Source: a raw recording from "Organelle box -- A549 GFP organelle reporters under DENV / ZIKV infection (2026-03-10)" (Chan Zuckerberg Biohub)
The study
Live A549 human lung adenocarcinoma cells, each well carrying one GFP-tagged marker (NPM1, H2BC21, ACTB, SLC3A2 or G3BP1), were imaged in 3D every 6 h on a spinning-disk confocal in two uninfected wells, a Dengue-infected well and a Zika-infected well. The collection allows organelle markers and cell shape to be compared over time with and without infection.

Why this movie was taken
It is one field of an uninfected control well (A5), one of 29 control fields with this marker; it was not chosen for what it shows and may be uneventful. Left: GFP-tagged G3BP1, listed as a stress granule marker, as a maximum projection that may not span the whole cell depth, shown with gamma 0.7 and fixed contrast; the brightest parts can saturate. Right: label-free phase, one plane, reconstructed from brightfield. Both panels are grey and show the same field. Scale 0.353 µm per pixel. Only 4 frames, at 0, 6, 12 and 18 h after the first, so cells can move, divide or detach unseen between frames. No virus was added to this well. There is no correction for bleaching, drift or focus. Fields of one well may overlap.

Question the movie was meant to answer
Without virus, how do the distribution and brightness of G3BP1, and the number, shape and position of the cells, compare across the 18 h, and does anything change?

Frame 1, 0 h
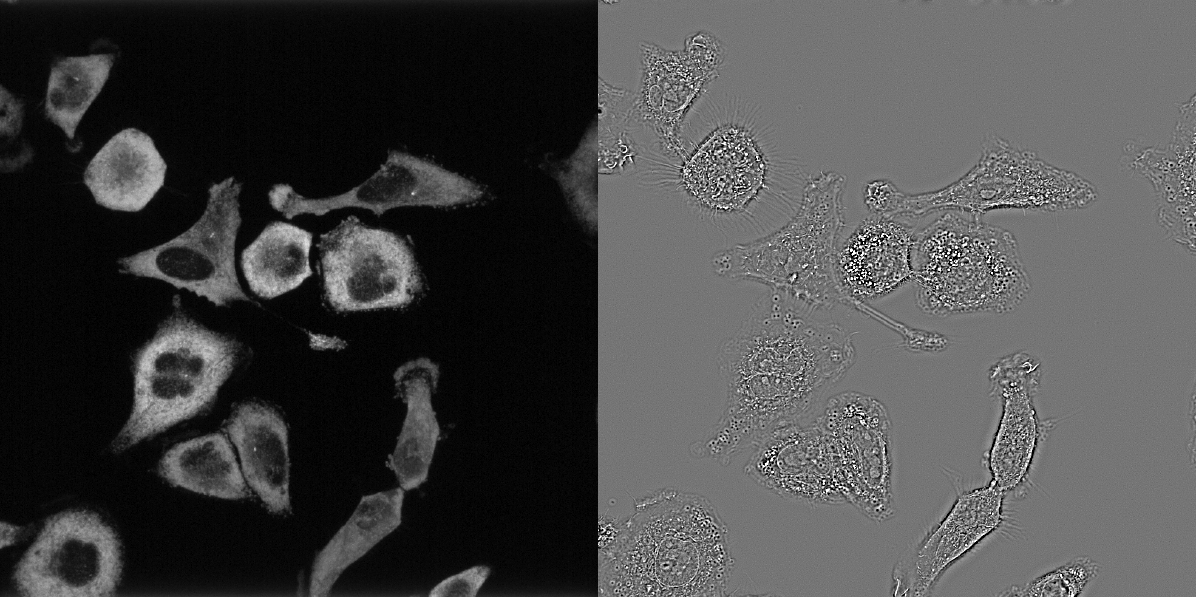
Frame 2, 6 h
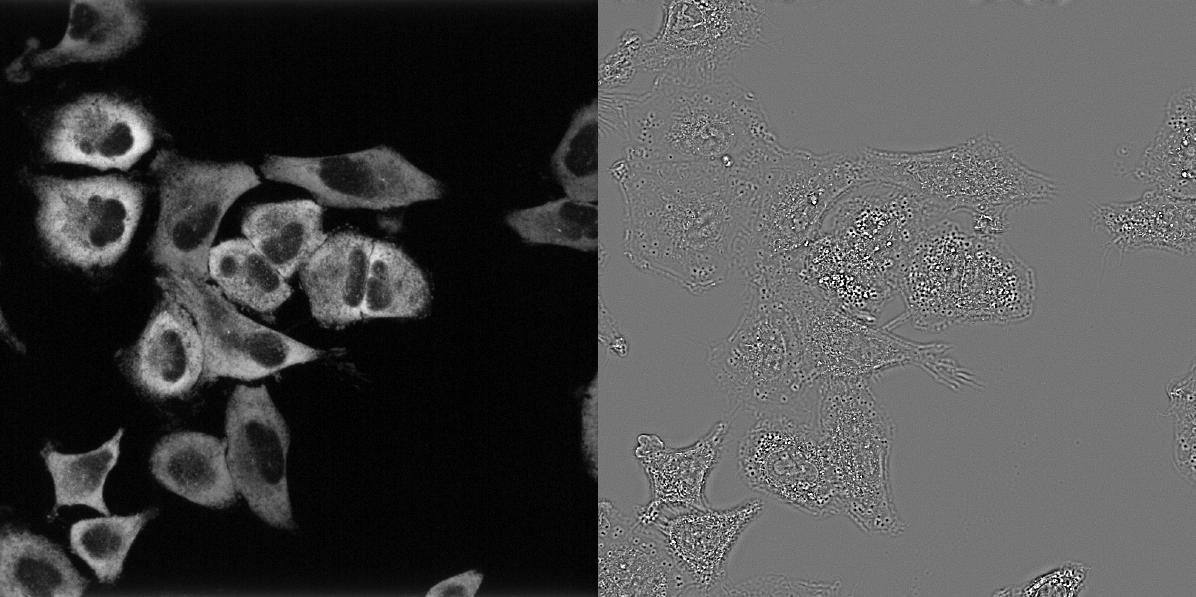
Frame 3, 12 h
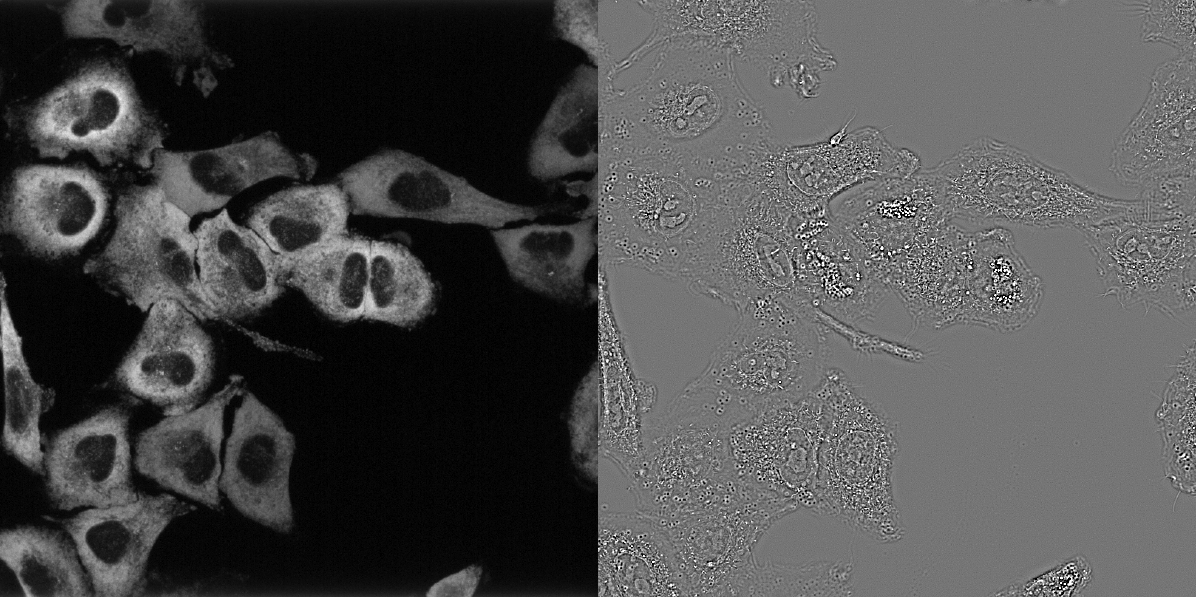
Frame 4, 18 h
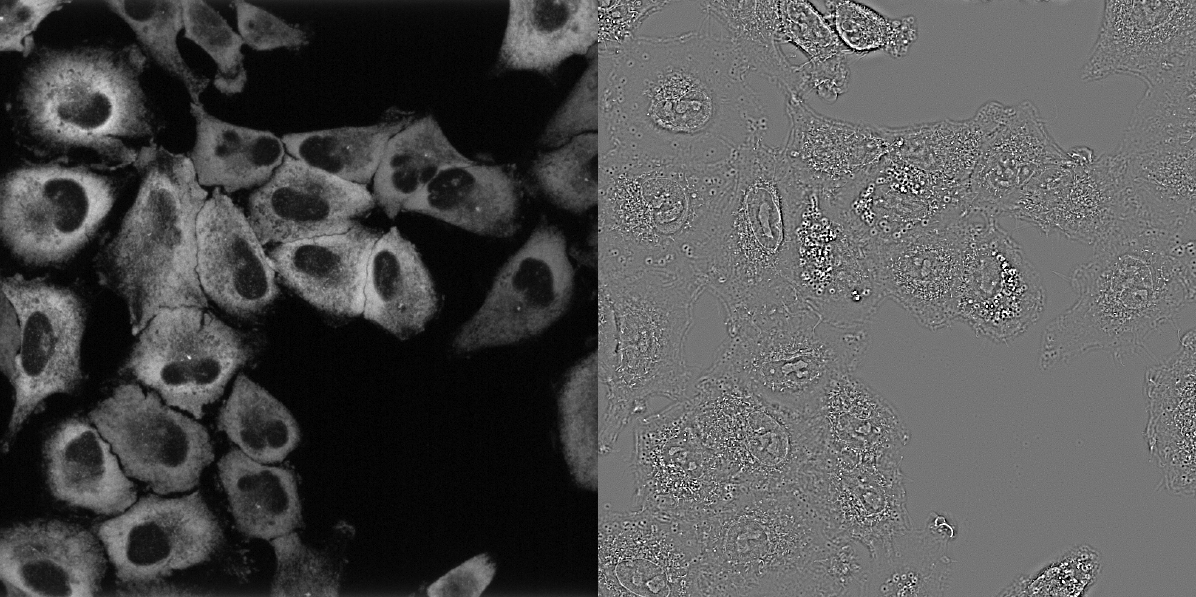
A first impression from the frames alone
Refractile granules become unequal between probable sisters after division, not at it. Phase shows refractile granules in both cells at 6 h, clustered in one cell at 12 h, and almost absent from its partner at 18 h while the other keeps a dense cluster. Because both carried them after the probable division, unequal partition does not explain this well. Loss by secretion, lipolysis or autophagy in one sister, transfer across a still-open bridge, or movement out of the single phase plane could. The granules are unidentified; lipid droplets, lysosomes and lamellar bodies are candidates. Transfer through a late bridge is the more unusual option, because the two cells stay closely apposed.

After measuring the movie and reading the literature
Granules fade from one of two neighbours
In one pair of adjoining human lung cancer cells, probably sisters, both were full of shiny granules at 6 h, but by 18 h one had almost none in the single imaged plane while its partner still had a dense crescent.

One of four granule-filled cells lost its visible granules; three did not. Three tests that would settle the meaning cannot be run here: other focal planes, a dye for the granules, and filming of the division.

At 0 h two granule-filled cells lie side by side in this uninfected well. At 6 h there are four, and two with parallel nuclei lie where the right-hand one was. They are probably sisters, but this is inferred.

At 6 h both are packed: 58 spots in the left cell, 48 in the right. At 12 h the counts are 15 and 35, at 18 h 4 and 54. The contrast ratio, left over right, falls from 1.45 to 0.78 to 0.40. Those ranges reflect outline error in a single pair. Against other cells of the same frame, the left cell drops from the top to the median, while its partner and two neighbours stay at the top. The 18 h difference is firm. The 12 h one is less so: the partner and a neighbour also dip and recover, and the lowest threshold reverses the order.

Could the single plane have produced this? Yes. Granules look dark at 6 h and bright or ringed later, and published work shows that droplet visibility depends on focus. The phase panel is one slice of a volume. Against this, neighbours remain granular in the same slice, the left cell's nucleoli are visible, and it shows no coarse halo at 18 h, though I had no blurred example to calibrate that. GFP voids failed as an independent check. I give the plane 28%.

Did the granules cross to the partner? From 6 to 12 h, when most visible loss occurred, the partner gained -23 to +4% of it; over the full 12 h, 11-32%. All three neighbours together gained 84% unscaled, but 13-50% after background subtraction. Wholesale transfer to the partner is not supported; partial transfer to any neighbour stays open. No bridge is seen.

I favour a one-sided reduction in the left cell at 58%. Breakdown, use and secretion cannot be told apart, nor can droplets, lysosomes and lamellar bodies.

No clean repeat was seen in five other movies, without systematic scoring. The nearest paper opened shows uneven vesicle sharing at telophase in T cells; only the later timing would be new. As one pair in one plane, this is a modest lead, not an established effect.

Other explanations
1) Granules of L outside the imaged plane, about 28%. For: one plane; granules are dark dots at 6 h and bright or ringed later; R and U counts dip and recover; droplet visibility depends on focus (PMC12914761). Against: neighbours stay visible in the same plane; L's nucleoli are visible at 18 h; no coarse halo (no blur positive control, so limited).
2) Transfer to R, or to U or D, about 7%. Against: R's gain matches -23 to +4% of L's loss over 6-12 h and 11-32% over 6-18 h, depending on background and scaling; a dark GFP line divides L and R at 6 h and no bridge is resolved. For: the balance is not zero, and the unscaled raw gain of R+U+D together (31.3) is 84% of L's loss (37.3); after background subtraction it is 13-50%. So partial transfer, including to non-partners, is open. The R/(U+D) comparison is blind to equal gain by all three.
3) Swap or incomer, about 4%: position, size and GFP speak against it; 6 h gaps leave it possible.
4) Outline, threshold or phase scaling, about 3%: jitter, thresholds at 18 h and same-frame references speak against it.
Unequal partition at division is not supported, since both cells are full at 6 h.

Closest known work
Nearest: PMC7867409 (opened at keyword passages): lytic vesicles are unevenly shared between sister T cells in telophase by random distribution. Same: sisters differ in vesicle load. Different: it arises at division, in another cell and organelle. Left as new: only the later timing, in one pair of probable sisters and one plane. PMC8836802 (opened at passages): lysosomes unequally inherited at mitosis in human neural stem cells. PMC4476149 (opened at passages): lipid droplets inside tunnelling nanotubes, a possible transfer route, with no sister depletion in the passages read. PMC12914761 (opened at passages): label-free imaging of droplets, with focus-dependent visibility. PMC13624778 and PMC12727127: search abstracts only, not opened.

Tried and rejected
GFP voids as a depth-independent count: did not separate granule-rich from granule-poor cells, and did not follow L's loss. Phase-deviation area: right direction, diluted by fine speckle. A single flat reference cell: replaced by 18-40 discs per frame. Field maps of strong contrast also pick rounded cells and edges, so no rate was taken from them. My first draft called phase contrast stable from a constant median; a normalised median cannot show that, so I dropped it. It also reported the transfer balance only relative to U+D; the less favourable unscaled balances are now included.

